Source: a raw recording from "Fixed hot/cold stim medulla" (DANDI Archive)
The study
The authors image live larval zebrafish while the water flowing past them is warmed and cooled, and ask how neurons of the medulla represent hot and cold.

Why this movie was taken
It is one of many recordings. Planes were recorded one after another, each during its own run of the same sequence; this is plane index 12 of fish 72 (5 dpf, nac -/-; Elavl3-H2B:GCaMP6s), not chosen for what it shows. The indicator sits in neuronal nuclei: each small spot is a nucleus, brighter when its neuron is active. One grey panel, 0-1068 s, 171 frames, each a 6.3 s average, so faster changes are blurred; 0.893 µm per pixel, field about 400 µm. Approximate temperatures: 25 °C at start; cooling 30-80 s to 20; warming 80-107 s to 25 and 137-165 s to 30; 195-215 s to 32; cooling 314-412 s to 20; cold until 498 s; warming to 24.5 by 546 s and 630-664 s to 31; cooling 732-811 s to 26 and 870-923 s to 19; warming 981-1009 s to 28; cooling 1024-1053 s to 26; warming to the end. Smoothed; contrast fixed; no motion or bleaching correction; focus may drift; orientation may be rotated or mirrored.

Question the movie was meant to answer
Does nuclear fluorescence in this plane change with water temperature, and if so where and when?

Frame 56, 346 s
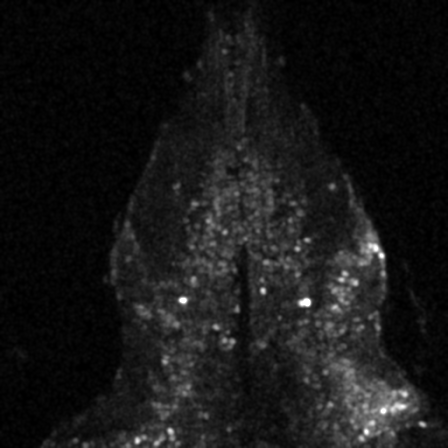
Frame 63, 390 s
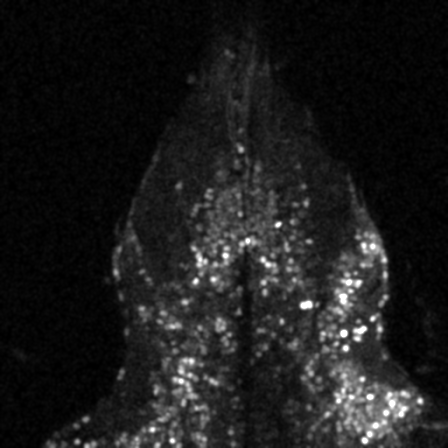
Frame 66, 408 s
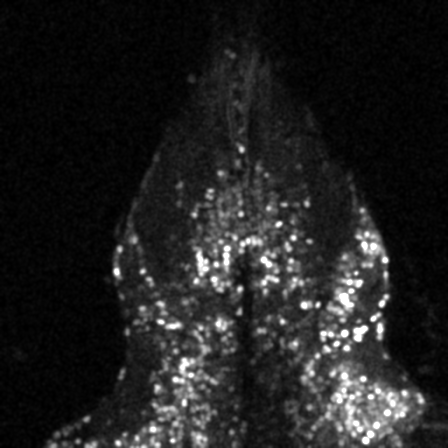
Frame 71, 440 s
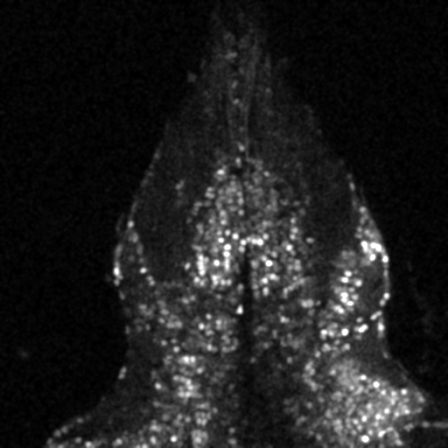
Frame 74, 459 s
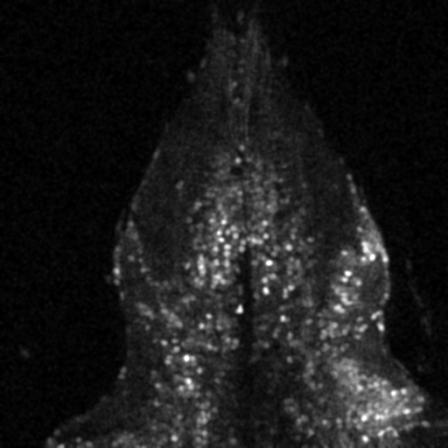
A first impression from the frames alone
Bilateral pair signals mild cooling with an upper and a lower limit and apparent hysteresis. Both nuclei switch on after a drop of only 1-2 °C from hot water (327 and 760 s). They stay bright through nearly steady water (811-870 s) and turn off near 20-23 °C while most other cells are rising (396-402 and 911-924 s). At similar intermediate temperatures reached by warming they are mostly dim. Onset occurs at different absolute temperatures, but offset falls in a similar cold range, so neither a thermometer nor a pure rate detector fits. Inference: a signal of being cooler than recently, gated off by deep cold or by inhibition from later recruits.

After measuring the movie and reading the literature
Brain cells that signal mild cooling
In one young zebrafish, three mirror-placed hindbrain nerve cells light up when the water becomes slightly cooler than it has recently been, and are dim again in lasting cold, but only one of the three clearly fades in both coolings while the water is still cooling.

Most temperature-responsive cells in this hindbrain plane brighten late in cooling, in water already cold (72 late against 18 early responders). The first reader saw a mirror-image pair that instead signals a small cooling and shuts off in deep cold. The first half holds; the second is weaker than stated.

What went against it: the cells are three, one on the left and a touching doublet on the right. Only the left clearly fades in both deep coolings while the water is still cooling, to 0.26 and 0.40 of its plateau. The doublet's outer cell falls to about half, and its inner cell to 0.90 and 0.33. Clipping of the brightest pixels and mixing within the doublet limit the right-hand measurement. All three are dim in sustained cold, but adaptation could explain that part.

What is seen: in 2 of 2 coolings from hot, 3 of 3 nuclei start after a drop of about 1.5-2 °C, at half height near 29 °C. From a 24.7 °C start they brighten almost at once, though the right cells are already raised. They stay bright through a minute of very slow drift from 25.7 to 24.4 °C. Frame averaging over 6.3 s could not produce this. The tissue shifts in depth with temperature, but frames with closely matching local anatomy show the cells off and on: 597 vs 610 s (0.88 left, 0.84 right), 308 vs 327 s (0.84, 0.85), 490 vs 867 s (0.80, 0.72).

Which rule fits? Tested on the untrained half, a fixed band fails (0.19/-0.45), so this is no thermometer. A cooling-rate rule (0.54/0.75) and an adapting rule (0.55/0.66) do fairly well. An adapting rule with suppression below about 20-23 °C does best (0.81/0.80; best of 20 time-shifted controls 0.43). Per nucleus that gain is robust for two of three and depends on the optimiser seed for the third. Only two coolings test it. Whether cold itself or later-recruited inhibition causes it is untested: silencing, small temperature steps and a calcium-insensitive reference were not available.

One event is open: all three flash at 616 s in nominally steady 25 °C water, and cells in two other planes, recorded in separate runs, peak at the same time. An unlisted temperature dip is plausible, not shown.

Similar traces occur in 3 of 5 other movies by a strict index. By a looser one, 18 of 70 early responders fade before the ramp ends. The mirror-image group was not found again. The nearest paper opened, PMC8374708, reports adapting responses to mild cooling in mouse lamina I neurons, growing with deeper cold. What may be new is the loss in deeper cold. No source paper was located.

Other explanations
1) Adapting cooling signal or rate detector (threshold about 0.02 °C/s, slow decay) with no cold gate; the final loss is then adaptation in the cold hold. For: rate alone predicts 0.54/0.75; Ra keeps 0.90 and Rb 0.50 of plateau at the end of the first deep ramp; the plateau drift (about -0.022 °C/s) is faster than the two drifts where the cells are off (-0.013, -0.017). Against: L falls to 0.26 and 0.40, and Rb to about 0.5, while cooling continues at about 0.1 °C/s. About 0.3.
2) Inhibition from later cold-recruited cells as the gate. For: coincidence with whole-field rise, and 72 late-cold ROIs against 18 early responders in this plane. Against: a whole-field gate predicts worse and unstably. The silencing test cannot be run here. This is a mechanism within the best explanation, not separable.
3) Upper limit on drive: 0.55 and about -0.7 to -1.0. About 0.05.
4) Depth drift alone: disfavoured by depth-matched on/off frames. About 0.05; it can bias amplitudes and the warm-branch comparison.
5) Swim-linked or spontaneous: no behaviour supplied, so not testable directly. The 616 s peak recurs in separate runs of planes 17 and 0, which favours a stimulus cause. About 0.05.
6) Fixed-band thermometer: rejected, 0.19/-0.45.

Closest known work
Nearest: PMC8374708 (opened, passages read): mouse lamina I projection neurons prefer innocuous cooling, average threshold 23±5 °C, and cooling responses decline when cold is held. Same: adapting response to mild cooling. Differs: mouse spinal cord; response grows with deeper cold with no obvious plateau until about 4 °C. What is left as new: loss of the response during deeper cooling (L in 2 of 2 coolings, others partial), in zebrafish hindbrain.
PMC10624821 (opened, passages): fly neurons from thermometer cells to rate-tracking ON cells; ON cells respond to heating and cooling alike.
PMC4843090 (opened, passages): insect cold receptors excited by cooling, inhibited by warming; peripheral.
PMC9831669 (opened, passages): mouse inhibitory Kcnip2 neurons tune cold sensitivity by feedforward inhibition; precedent for rival 2 only.
PMC13121368 (not opened): zebrafish activity mapping.

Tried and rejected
First traces put both right ROIs on one peak (a check reports Ra=Rb); re-measured with separate centres. First script failed on an import. Cleft-brightness depth proxy was noisy; replaced by anatomical similarity. Measurements against my reading: gated fits unstable or bad in two plane-17 cells (-3.65, -2.11) and no gain from the gate in plane-15 [181,211] or fish-85 [290,190]; Ra gated fit 0.20 in one seed and Ra at 0.90 of plateau at the first ramp's end. Cooling rate with free decay does fairly well (0.54/0.75). The 616 s transient is unexplained by the listed temperatures; not clear in plane 15; fish 85 and 95 mean peaks fall at 597 and 635 s. Averaging and display: each frame averages 6.3 s and is smoothed and clipped at 255. Averaging cannot create plateaus of a minute or more, or the mirror arrangement, but it blurs onset and offset by about one frame; smoothing mixes the two touching right nuclei; clipping can hide partial decline, mainly on the right. Temperatures are approximate breakpoints, interpolated linearly.

